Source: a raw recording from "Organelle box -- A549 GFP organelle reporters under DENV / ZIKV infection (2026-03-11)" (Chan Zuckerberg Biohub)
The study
Live A549 human lung adenocarcinoma cells, each well carrying one GFP-tagged organelle marker, were imaged in 3D every 6 hours on a spinning-disk confocal, in two uninfected wells, one Dengue-virus well and one Zika-virus well per marker. The archive says only that filming began a few hours after virus was added to the infected wells, and gives no dose.

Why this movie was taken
It is one of 17 uninfected control fields for GOLGA2 (wells A6 and B6; this one is B6), for comparison with 9 Dengue and 9 Zika fields. It was not chosen for any event. Left: GFP-tagged GOLGA2, a Golgi marker, as a maximum projection that may not span the full cell depth, reduced in size, gamma 0.7; the brightest parts can saturate. Right: label-free phase of the same field, one plane. There are 4 frames, at 0, 6, 12 and 18 h after the first; 0.353 µm per pixel. Cells can move, divide or detach unseen between frames. Bleaching, drift and focus are uncorrected. Fields of one well may overlap.

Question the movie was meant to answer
Without virus, what do the GOLGA2 signal and the cells look like over 18 h, and what, if anything, changes?

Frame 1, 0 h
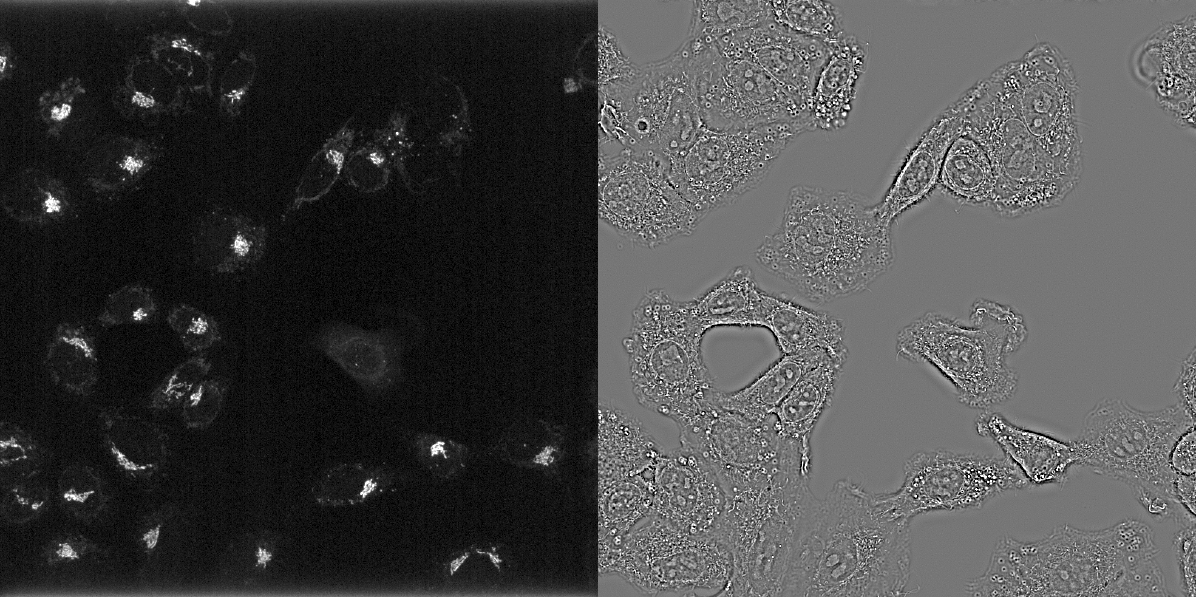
A549 cells here carry GFP on GOLGA2 (GM130), a matrix protein on the cis face of the Golgi, where cargo arrives from the ER. In other mammalian cells, GM130 works with p115 and GRASP65 to tether incoming vesicles and help link stacks into a ribbon, while dynein gathers those stacks near the centrosome. The ribbon is dismantled at mitosis and rebuilt in the daughters. Flaviviruses remodel the ER and send new virions through the Golgi, so these uninfected cells show how much Golgi shape varies without virus.

Most cells now have an interphase Golgi: GOLGA2 concentrates in one juxtanuclear mass, a compact knot of short elements in some and a longer ribbon curving along the nucleus in others. Phase shows spread cells in loose islands, with nuclei and nucleoli intact and open substrate for migration or growth. Weak GOLGA2 signal around nuclei and in the cytoplasm may be an unassembled or ER-associated pool, or partly autofluorescence.

The population is not uniform. The broad, flat part of the upper cluster holds two large nuclei whose outlines touch, each with its own scattered GOLGA2 puncta, so it is either one binucleate cell or two overlapping cells. An isolated, ruffled cell shows only diffuse signal. Without virus, that could reflect poor marker expression, stress, or a Golgi outside the projected depth.

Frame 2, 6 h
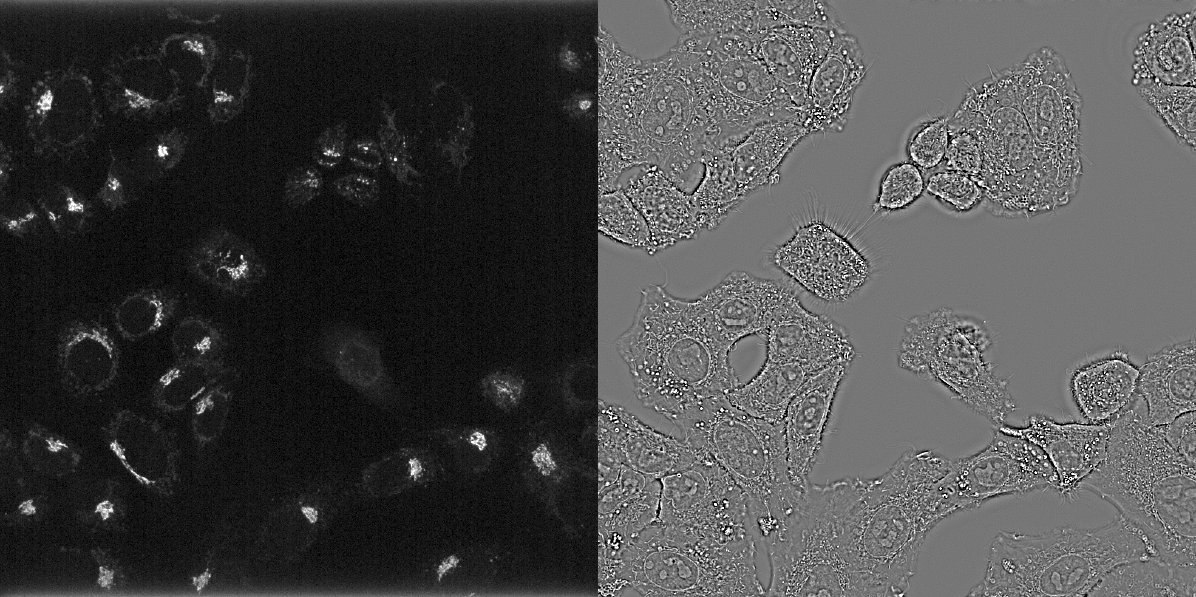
The population is proliferating, and its Golgi are reorganising without virus. Beside the two large nuclei of the upper cluster, two neighbours have been replaced by four small, compact cells, most simply two divisions completed unseen. Each carries its own GOLGA2 clusters, smaller and more broken up than the presumed parents' knots and dimmer in two of the four, as expected if daughters inherit Golgi fragments and are still rebuilding a ribbon. The cluster to their left has probably divided too: each of two cells along its free edge has given way to a neighbouring pair, each cell with its own Golgi, although cells could also have moved in.

The contracted cell between the islands has pulled back onto retraction fibres, and its compact knot has opened into short, curved elements. That fits ribbon unlinking before mitosis, when kinases phosphorylate GRASP proteins and GM130, but detachment or stress could also round it. A newly compact cell in the lower right island, with grainy GOLGA2, is equally ambiguous.

In the ring-shaped island, cells have spread into the central gap, shrinking it to roughly a quarter of its area. One Golgi there has changed from a knot to an arc along the nucleus, so compactness can change within 6 h. The isolated cell stays diffuse and has elongated, making a brief mitotic state an unlikely explanation.

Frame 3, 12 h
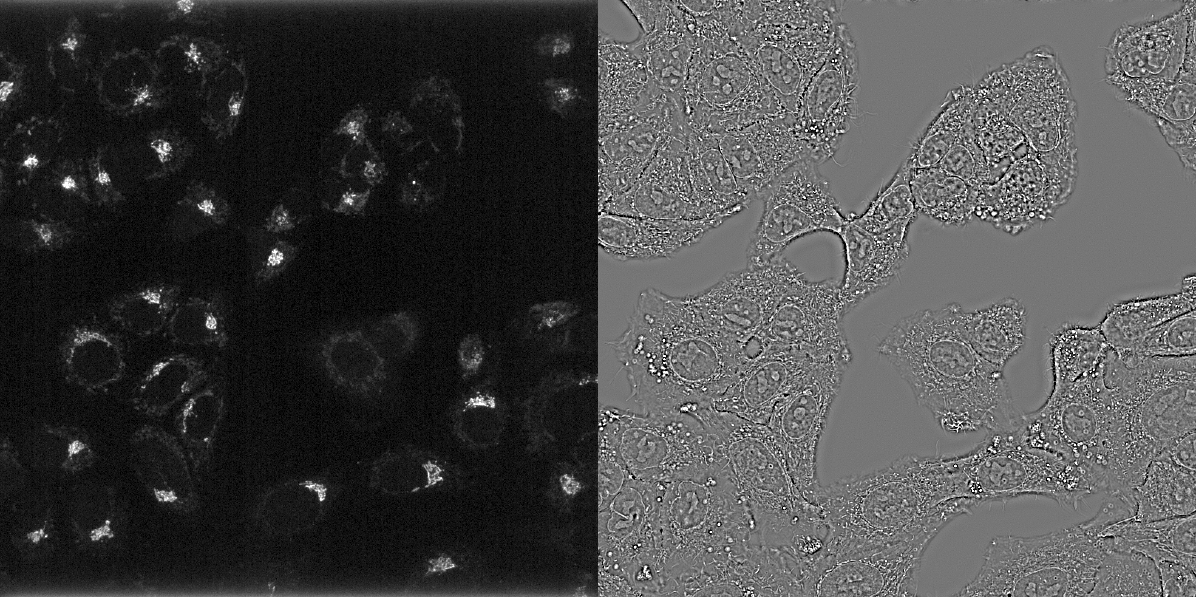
The compact cells from 6 h have largely respread, and their Golgi are again juxtanuclear. Three of the quartet have flattened into the upper cluster, with GOLGA2 gathered into larger clusters, as expected if daughters relink Golgi fragments and dynein draws them toward the centrosome. This strengthens the post-mitotic reading.

A new division has probably just ended in the same cluster. One of its two large nuclei has been replaced by two coarsely granular cell bodies facing each other across a narrow cleft, each with faint, scattered GOLGA2, while the other nucleus remains. The large flat region was therefore probably two cells, and the granularity fits daughters that have yet to flatten, though stress could also coarsen the cytoplasm.

The contracted cell is gone, and three spread cells now bridge the islands there, each with a knot. One is probably the fourth quartet cell; the other two flank the site and are most simply daughters of the contracted cell, which supports mitosis as the reason its Golgi had opened.

The ring-shaped island has almost sealed its central gap by spreading. Within it, one Golgi arc has condensed into a knot while another persists along its nucleus, so ribbon shape varies between cells and over time without virus.

The isolated cell now has a smaller companion, also without a Golgi focus. Its own signal has withdrawn from over the nucleus into a ring around it, partly because it has flattened. They may be sisters sharing weak marker expression, though a low-expressing neighbour could have arrived.

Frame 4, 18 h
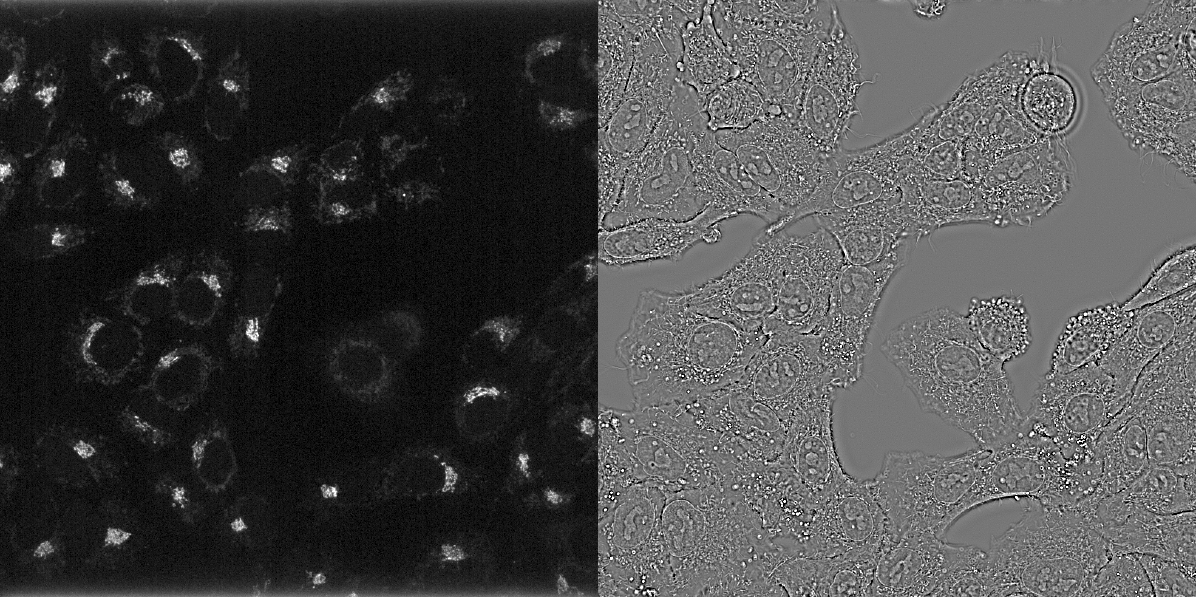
The uninfected population keeps dividing and closing gaps, while most of its Golgi stay assembled. Cells have nearly filled the hole between the upper cluster and its neighbours, leaving a sliver, and have sealed the ring-shaped island's centre, probably by spreading and migration. In the left cluster, one flat cell has given way to two small, compact cells pressed together, with GOLGA2 broken into loose clusters, most simply a new pair of daughters. One cell flanking the ring-shaped island has a compact knot of near-parallel GOLGA2 elements.

In the island, one knot has opened into a crescent. A neighbouring cell keeps its arc, but the arc has swung from the top to the left side of its nucleus. Compactness and position therefore both change, fitting reversible ribbon remodelling rather than progressive fragmentation. In RPE1 cells, Golgi are compact in G1 and extend along the nuclear envelope in S and G2 [PMC7290758], so cell-cycle stage may explain some of this variety.

At the upper cluster's edge, a cell has rounded to about 19 µm across on retraction fibres, with only faint, unfocused GOLGA2. It is probably the second of the two original large cells, whose nucleus is no longer seen among the flat ones. Mitotic Golgi dispersal is likely, but GOLGA2 was already dim there and no chromosome plate is clear, so detachment remains possible. The two granular bodies beside it have flattened into cells with one clear nucleus each and still scattered GOLGA2, which supports division rather than stress.

The isolated cell still lacks a Golgi focus. Its companion has thickened and become coarsely granular without obviously shrinking, perhaps from stress or approaching division.

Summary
GOLGA2 (GM130) marks the cis-Golgi. In other mammalian cells it helps tether incoming vesicles and link stacks into a ribbon, which dynein holds near the centrosome and which is taken apart for mitosis. At 0 h, most of these uninfected A549 cells held one juxtanuclear knot or ribbon. By 6 h, four compact cells with small, broken-up GOLGA2 clusters had replaced two neighbours, probably through two unseen divisions; the left cluster had probably divided too, and a contracted cell had an opened Golgi. By 12 h, the quartet had largely respread with larger GOLGA2 clusters, consistent with post-mitotic reassembly; two spread cells flanked the contracted cell's site, probably its daughters; and one of two large, dim cells in the upper cluster had become two granular bodies across a cleft, probably another division. By 18 h these had flattened, the other large cell had probably rounded with faint, unfocused GOLGA2, perhaps in mitosis, and a new compact pair had appeared in the left cluster. Meanwhile open substrate fell from about 44% to 20% of the field, the ring-shaped island sealed its gap and neighbouring clusters joined, through spreading, migration and proliferation. Individual ribbons shifted between knot and arc throughout, but most stayed juxtanuclear.

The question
The movie answers this partly. Without virus, most cells keep a focused, juxtanuclear GOLGA2 signal in all four frames, and I see no population-wide trend toward dispersal. Distinct bright GOLGA2 clusters, a rough guide to Golgi number, rise from about 28 to 36, 39 and 44, while their median bright area falls from about 25 to 19 µm²; division into smaller daughter Golgi fits this, but bleaching could contribute. Two other uninfected fields, one from each control well, also fill in and gain clusters. What changes is cell crowding, the shape of individual ribbons and Golgi organisation around probable divisions in every interval. A minority of cells has scattered or diffuse GOLGA2 from 0 h onward, here and in both other control fields, so such cells alone cannot be taken as evidence of infection. Six-hour gaps hide divisions and cell identities, and projection, saturation and uncorrected bleaching prevent judging modest intensity changes. One field cannot give control frequencies.

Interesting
1. The isolated cell lacks a Golgi focus in all four frames, as does its companion at 12 and 18 h. Another field of this well also holds adjoining cells with diffuse signal and no focus through 18 h, so this is not unique. Weak or mislocalised marker is likelier than a missing Golgi; confidence is moderate. Staining endogenous GM130 and a trans-Golgi protein would separate these, and lineage tracking would test sisterhood.

2. The two large cells of the upper cluster keep dim, scattered GOLGA2, and after one probably divides, both daughters still do at 18 h. A single binucleate cell is now less likely, because one nucleus was replaced by two cells while the other stayed in place. Inherited low expression or an inherited loose Golgi could explain this; confidence in the division is moderate, in the cause low. Imaging every few minutes with a DNA marker, then staining endogenous GM130, would test both.

3. A cell on the outer side of the ring-shaped island keeps an arc along its nucleus in every frame, but the arc travels roughly a quarter-turn around the nucleus, mostly between 12 and 18 h. The shape is therefore held while its position is not. In RPE1 cells the Golgi extends along the nuclear envelope in S and G2 [PMC7290758], so a long stay in those phases is one explanation; I am fairly sure of the persistence but not of the cause. Imaging every few minutes with cell-cycle, tubulin and centrosome markers would test it.

